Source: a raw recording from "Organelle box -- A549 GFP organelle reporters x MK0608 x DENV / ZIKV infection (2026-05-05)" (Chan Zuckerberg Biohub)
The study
Live human lung adenocarcinoma cells (A549), each well carrying one GFP organelle marker and one mCherry virus reporter, are filmed with or without dengue or Zika virus, and with the replication inhibitor MK-0608 or its solvent DMSO.

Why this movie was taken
It is one of 16 fields of the uninfected, DMSO-treated control well; no virus and no antiviral here. Fields may overlap and are not independent replicates. Top left: GFP-G3BP1, a stress granule marker (maximum projection, perhaps not the cells' full depth). Top right: label-free phase, one plane. Bottom left: mCherry pAL40, a dengue infection sensor; from general knowledge, such sensors are anchored in the endoplasmic reticulum and move to the nucleus when cut by viral protease. Bottom right: merge, GFP green, mCherry magenta. Spinning-disk confocal, 0.353 µm per pixel. Only 4 frames, at 0, 6, 12 and 18 h after the first, so cells may move, divide or detach unseen. Fixed contrast, gamma 0.7; the brightest parts can saturate. No bleaching, drift or focus correction.

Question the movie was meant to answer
Without virus or antiviral, how are G3BP1 and the sensor distributed, and do they, or the cells' number and shape, change over 18 h?

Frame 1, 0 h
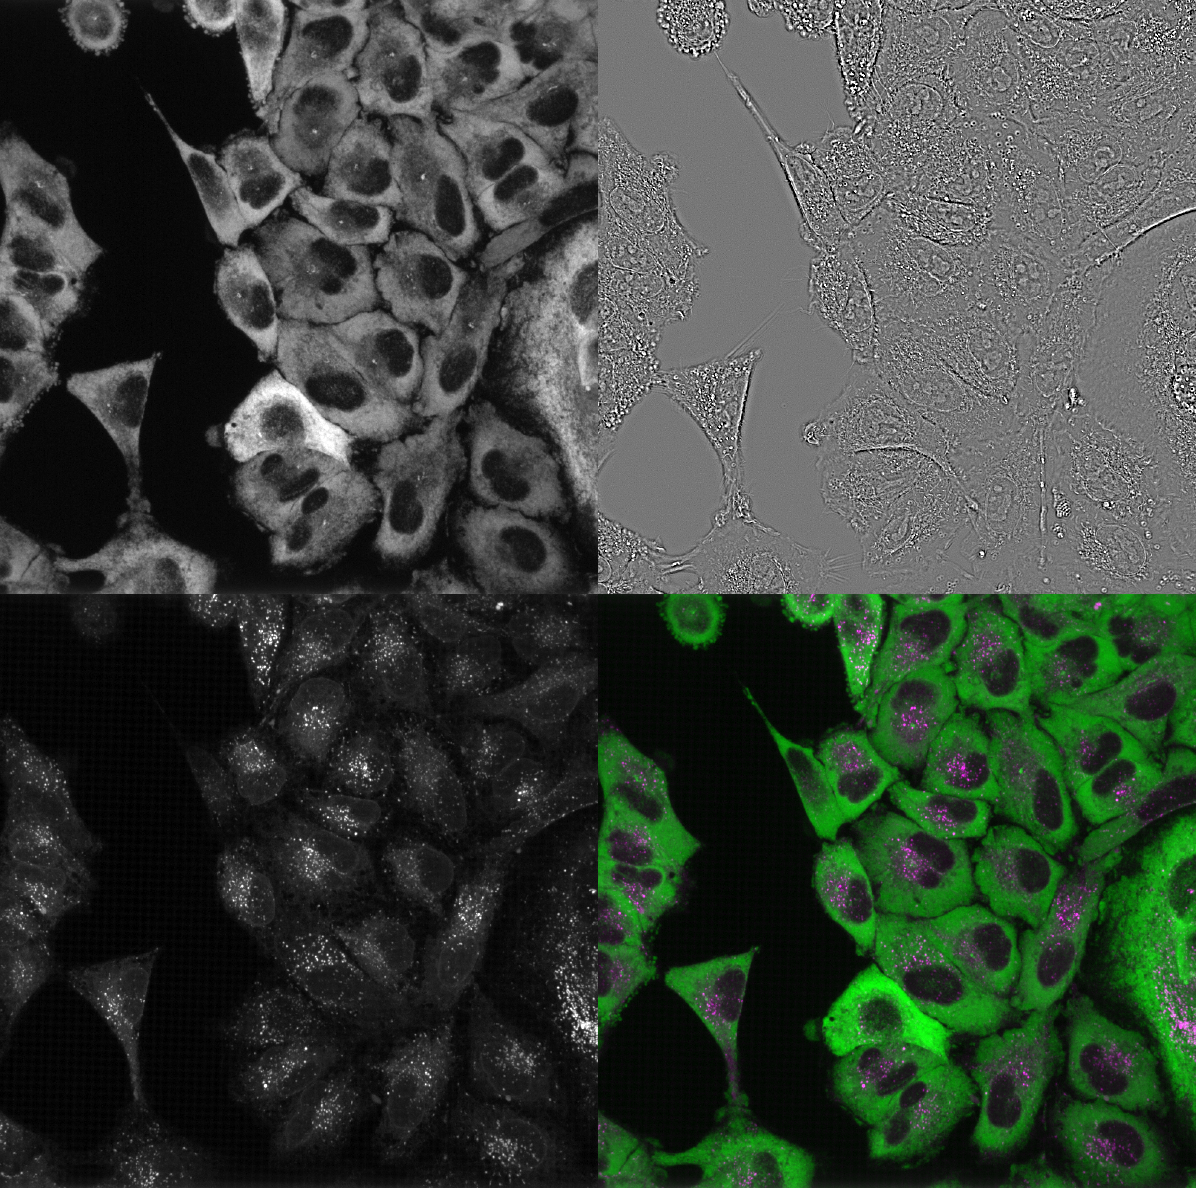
These A549 cells, epithelial in origin, form a cohesive but incomplete sheet that leaves about a quarter of the field as open substrate, and they show no sign of stress. G3BP1 is an RNA-binding protein that normally stays dispersed in the cytosol. From other work, when stress releases mRNA from polysomes, G3BP1 promotes condensation of that RNA into stress granules (PMC10824102). Here it fills the cytoplasm smoothly and is largely excluded from nuclei. Roughly half of the cells carry one or a few tiny bright spots, often a close pair beside the nucleus; spots so few and so regularly placed suggest a constitutive structure, perhaps near the centrosome, rather than a stress granule response. One cell at the sheet edge is far brighter, probably from higher expression of the reporter.

The dengue sensor should stay tethered to ER membrane unless viral protease cuts it. It gives a faint cytoplasmic haze plus many puncta clustered beside the nuclei. Nuclei are not empty of it: most carry an even haze about as bright as the surrounding cytoplasm, often with a faint rim that fits ER-continuous nuclear envelope. With no virus here, that haze is background rather than evidence of cleavage. The puncta may be sensor in lysosomes or aggregates, or autofluorescence.

Most cells are flat and polygonal, several look binucleate or have lobed nuclei, and a giant cell lies at one margin with part of its nucleus in view. Two rounded, blebbed cells near the gap are probably loosely attached; in the one fully in view, G3BP1 is dimmer in the middle, as if a nucleus is intact, which argues against metaphase. Cells beside the gap extend tapering processes.

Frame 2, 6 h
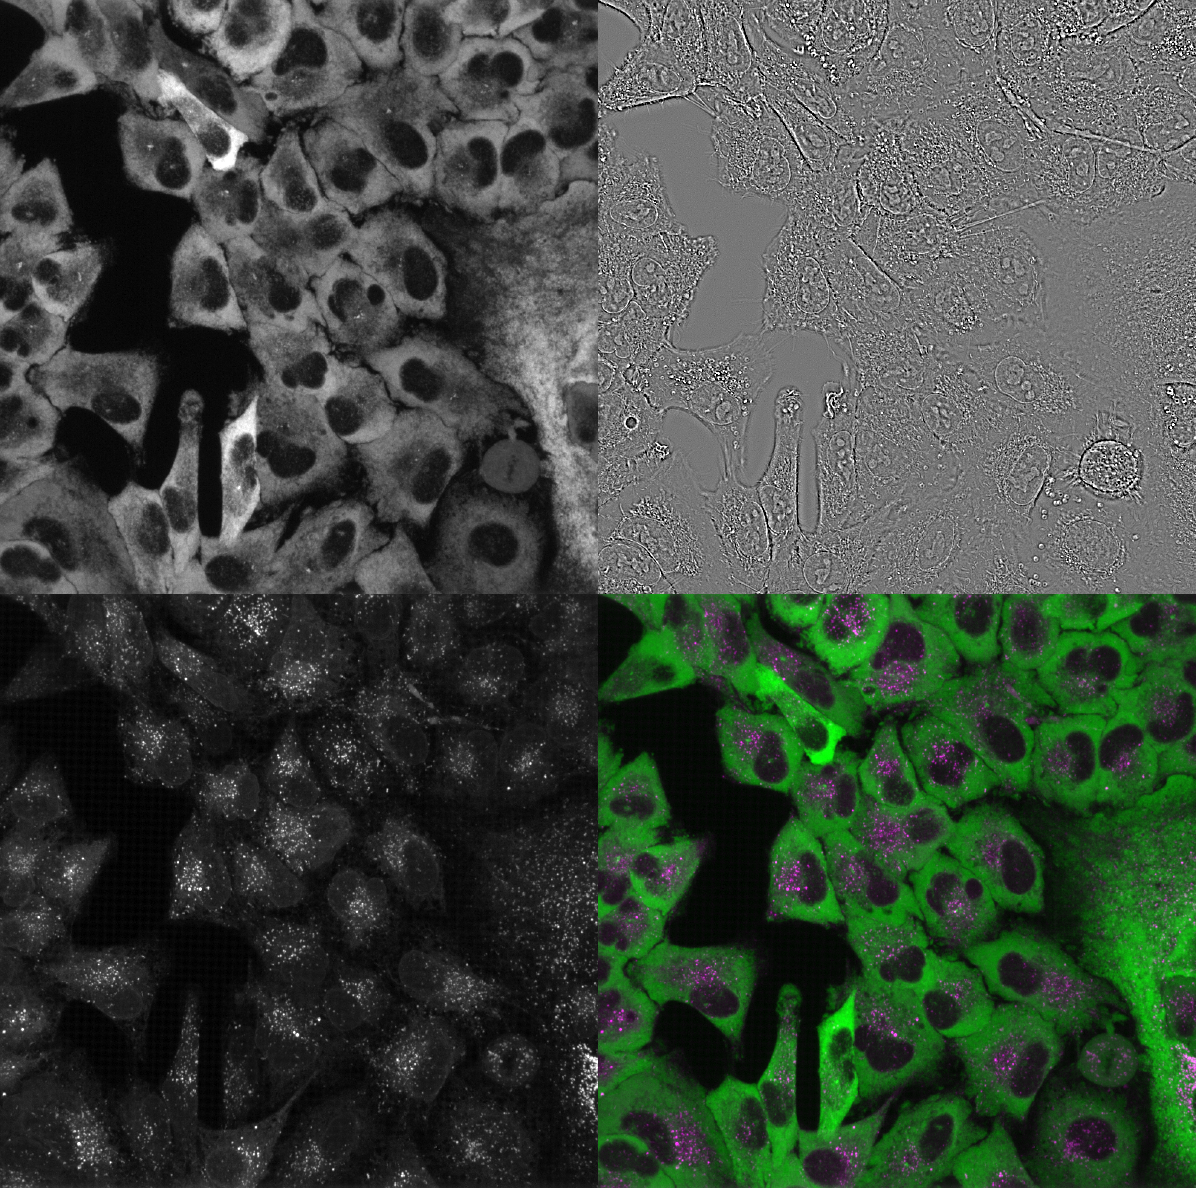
The uninfected cells keep moving and dividing, and the sheet closes in on the open substrate. Bare substrate has fallen from about a quarter of the field to about a tenth, with flat cells along both sides and a slender, blunt-tipped cell reaching into the gap. Roughly 50 cells are in view, against about 40 at the start. Crawling, spreading and division could all contribute, and six-hour steps cannot separate them or link most cells between frames.

The giant cell at the margin now takes up more of the field, about 4,300 µm² in view against 2,900 µm² before, so it has spread or slid inward, unless a second large cell adds to it. One cell beside it has rounded up, probably in metaphase. Its G3BP1 now fills the cell apart from a central dark bar, as expected if the nuclear envelope has broken down and aligned chromosomes exclude the protein. Sensor puncta lie on both sides of this bar. The two rounded cells by the gap are no longer recognizable; they may have spread, divided or left.

Elsewhere G3BP1 remains diffuse, with only the same sparse specks, so there is still no stress granule response. Sensor puncta remain mostly perinuclear. Interphase nuclei keep a haze no stronger relative to the cytoplasm than at the start, so again nothing points to cleavage. Two very bright G3BP1 cells are now present; whether either is the earlier one is unclear.

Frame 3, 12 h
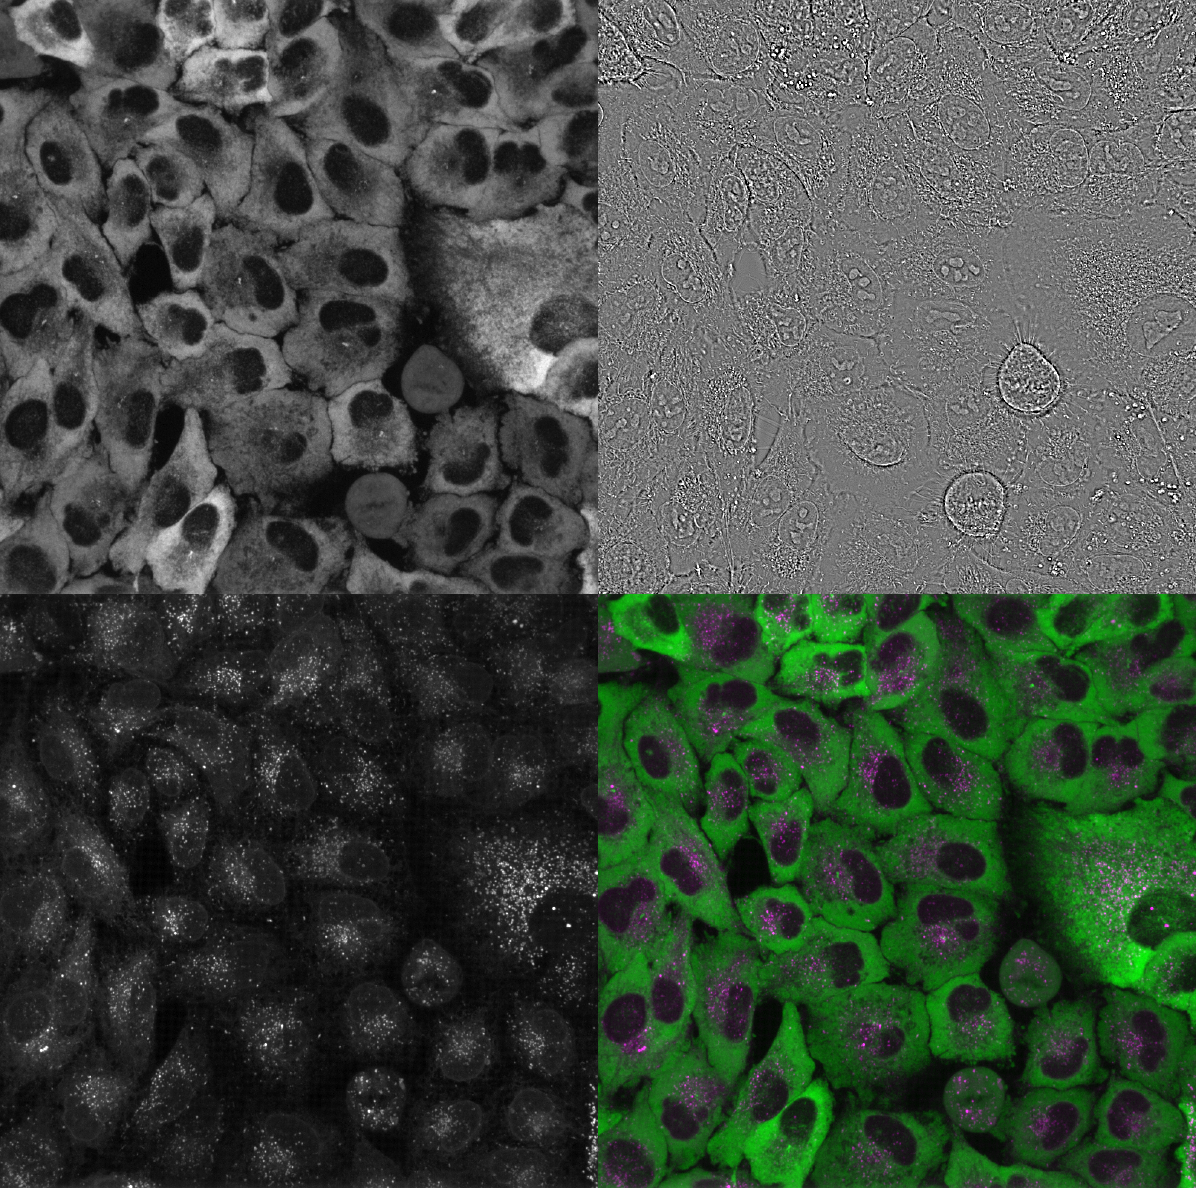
The uninfected cells have nearly closed the sheet: bare substrate is down to a few small holes, roughly 2–3% of the field, bordered by flat cells with intact margins. Crawling and spreading probably did most of this, helped by division, but their shares cannot be measured here. The giant cell has given ground. About 3,500 µm² of it is in view, a large nucleus can be seen again, and ordinary-sized cells sit where its lower part lay, beside a bright strip at the margin rich in sensor puncta that may belong to it or to a second large cell. It probably moved or pulled in.

Two cells near it are round, ringed by fine fibres that probably mark where they retracted while still attached. In both, G3BP1 spreads through the cell without a dark nucleus but dips along a narrow central band, and sensor puncta lie on both sides. Both are therefore probably at or near metaphase, their aligned chromosomes excluding G3BP1. The 6 h metaphase cell cannot be traced; since metaphase usually lasts under an hour or so, these are probably new divisions.

G3BP1 stays smooth apart from the sparse specks, so closing the sheet and dividing trigger no stress granule response. Sensor puncta remain perinuclear. The faint nuclear rims and interior haze are as before, about level with the cytoplasm, and give no sign of cleavage. The giant cell's nucleus is an exception, clearly darker than the puncta-filled cytoplasm around it.

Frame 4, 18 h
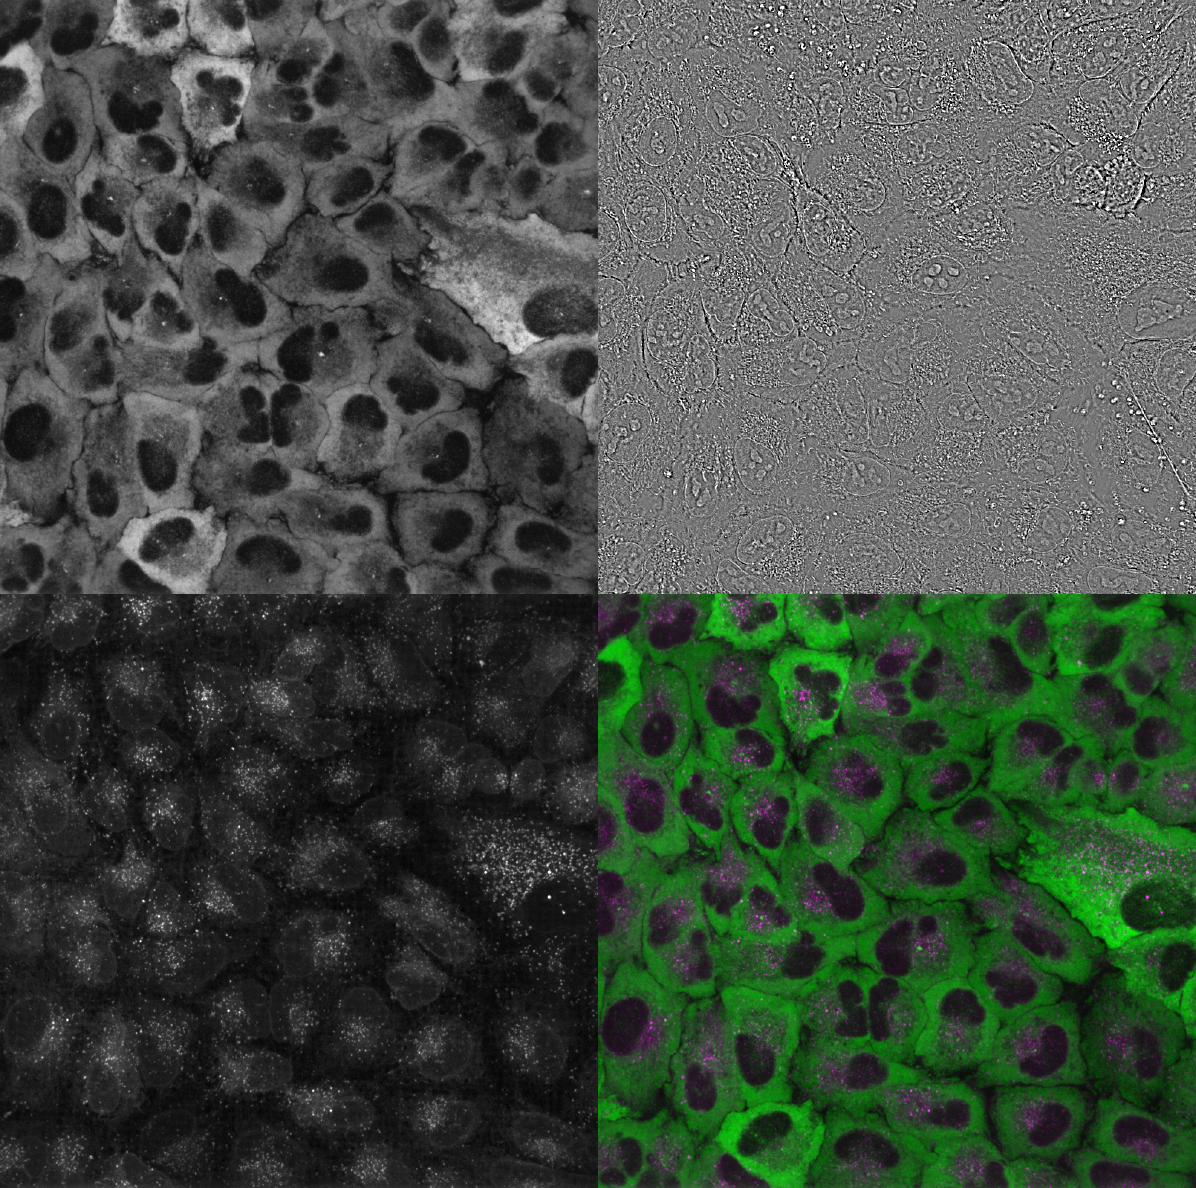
The uninfected cells have completed the sheet: the last sizeable holes are filled, leaving only thin seams, and the cells are more tightly packed, with about 65 in view and a mean area some 13% smaller than six hours ago. Division supplied some of them, though migration into the field cannot be excluded. Neither round cell from 12 h remains. Where the one nearer the giant cell stood, two flat neighbours now lie side by side, and these are probably its daughters. Beside the giant cell, a compact pair with small re-formed nuclei is still rounded in phase, and their sensor puncta cluster face to face across the shared border, as expected of sisters that have just finished dividing. Two other neighbours with mirror-image nuclei could also be sisters, from a division not caught.

The giant cell occupies a narrower area, about 2,300 µm² in view, with a ragged margin, beside ordinary cells in its former territory. It may have retracted, been crowded or moved partly out of view.

G3BP1 remains diffuse, with isolated specks, so crowding has not triggered a stress granule response. Sensor puncta stay mostly perinuclear. Faint haze fills most nuclei at about the level of the surrounding cytoplasm or slightly above it, as earlier, without strong accumulation. Overlying ER alone may not explain it, because G3BP1 over the same nuclei falls to about a fifth; nuclear envelope, a little untethered sensor or autofluorescence could add to it. It sets the background for judging cleavage in infected wells.

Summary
A549 cells spread, crawl and divide until neighbours fill the free substrate. At 0 h this uninfected sheet left about a quarter of the field bare. By 6 h that was about a tenth and one rounded cell was probably in metaphase; by 12 h only small holes remained, and two more rounded cells, each with a central band excluding G3BP1, were probably in metaphase. By 18 h the sheet was essentially continuous, two flat cells stood where one of these had been, and another pair had just divided. Cells in view rose from about 40 to about 65. Migration, spreading and division could all have contributed, but six-hour steps cannot separate them.

G3BP1 stayed diffuse in the cytoplasm and largely out of interphase nuclei, with only sparse specks. This suggests that most of it was not condensed with stalled mRNA, as happens when stress halts translation. In the mitotic cells it spread throughout, as expected once the nuclear envelope breaks down. The dengue sensor remained a faint haze with mostly perinuclear puncta. Most nuclei carried haze about level with the cytoplasm, often with a faint rim, at every time. The giant cell filled more of the field at 6 h, then less at 12 and 18 h.

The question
The movie answers this partly. All four frames show diffuse cytoplasmic G3BP1 without a stress granule response, and sensor in perinuclear puncta with no strong nuclear accumulation. The sensor is not excluded from nuclei as G3BP1 is: its nuclear haze roughly matches the cytoplasm, and infected wells must be judged against that baseline. In a related ER-anchored reporter, mock-infected cells showed no nuclear translocation over a similar period (PMC9640912). Both distributions look stable at the sampled times, although brief granules could be missed. The brightest sensor puncta are about 30% dimmer and slightly broader at 18 h, also dimming in two of three other uninfected fields. Average sensor signal in cells hardly changed, so softer focus or redistribution fits better than bleaching alone.

Cell coverage and density clearly rise from 0 to 18 h, and cells change from spread, some with tapering processes, to compact polygons. How much comes from division rather than migration remains unresolved. This is one field of one well, without a stressed or infected comparison here.

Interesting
1. The giant cell has a large nucleus (partly in view at 0 h, clear at 12 and 18 h) and many sensor puncta spread through a wide area around it. It may be polyploid or senescent, with altered organelle positioning. Its size is clear, its cause is a guess, and its identity across frames is only likely; a second large cell may share that margin. DNA content, senescence-associated β-galactosidase and microtubule staining would test this.

2. Many nuclei are lobed or indented, and sensor puncta often sit in or beside the indentation. Lysosomes or aggregates may gather around a centrosome there. I am moderately sure of the pattern, unsure of the cause. LAMP1 and pericentrin staining would test it, with sensor-free cells to check autofluorescence.

3. Roughly a third to a half of the cells carry one or a few G3BP1 specks, often a close pair near the nucleus, at every time and in other uninfected fields, with or without MK-0608. They tend to lie where sensor puncta cluster but do not coincide with individual puncta beyond chance, so shared broad-spectrum autofluorescence is less likely. Centrosome-associated protein or small condensates remain possible; confidence in either is low. Staining for PABP1 and pericentrin, plus cycloheximide, which inhibits stress granules, would distinguish them.

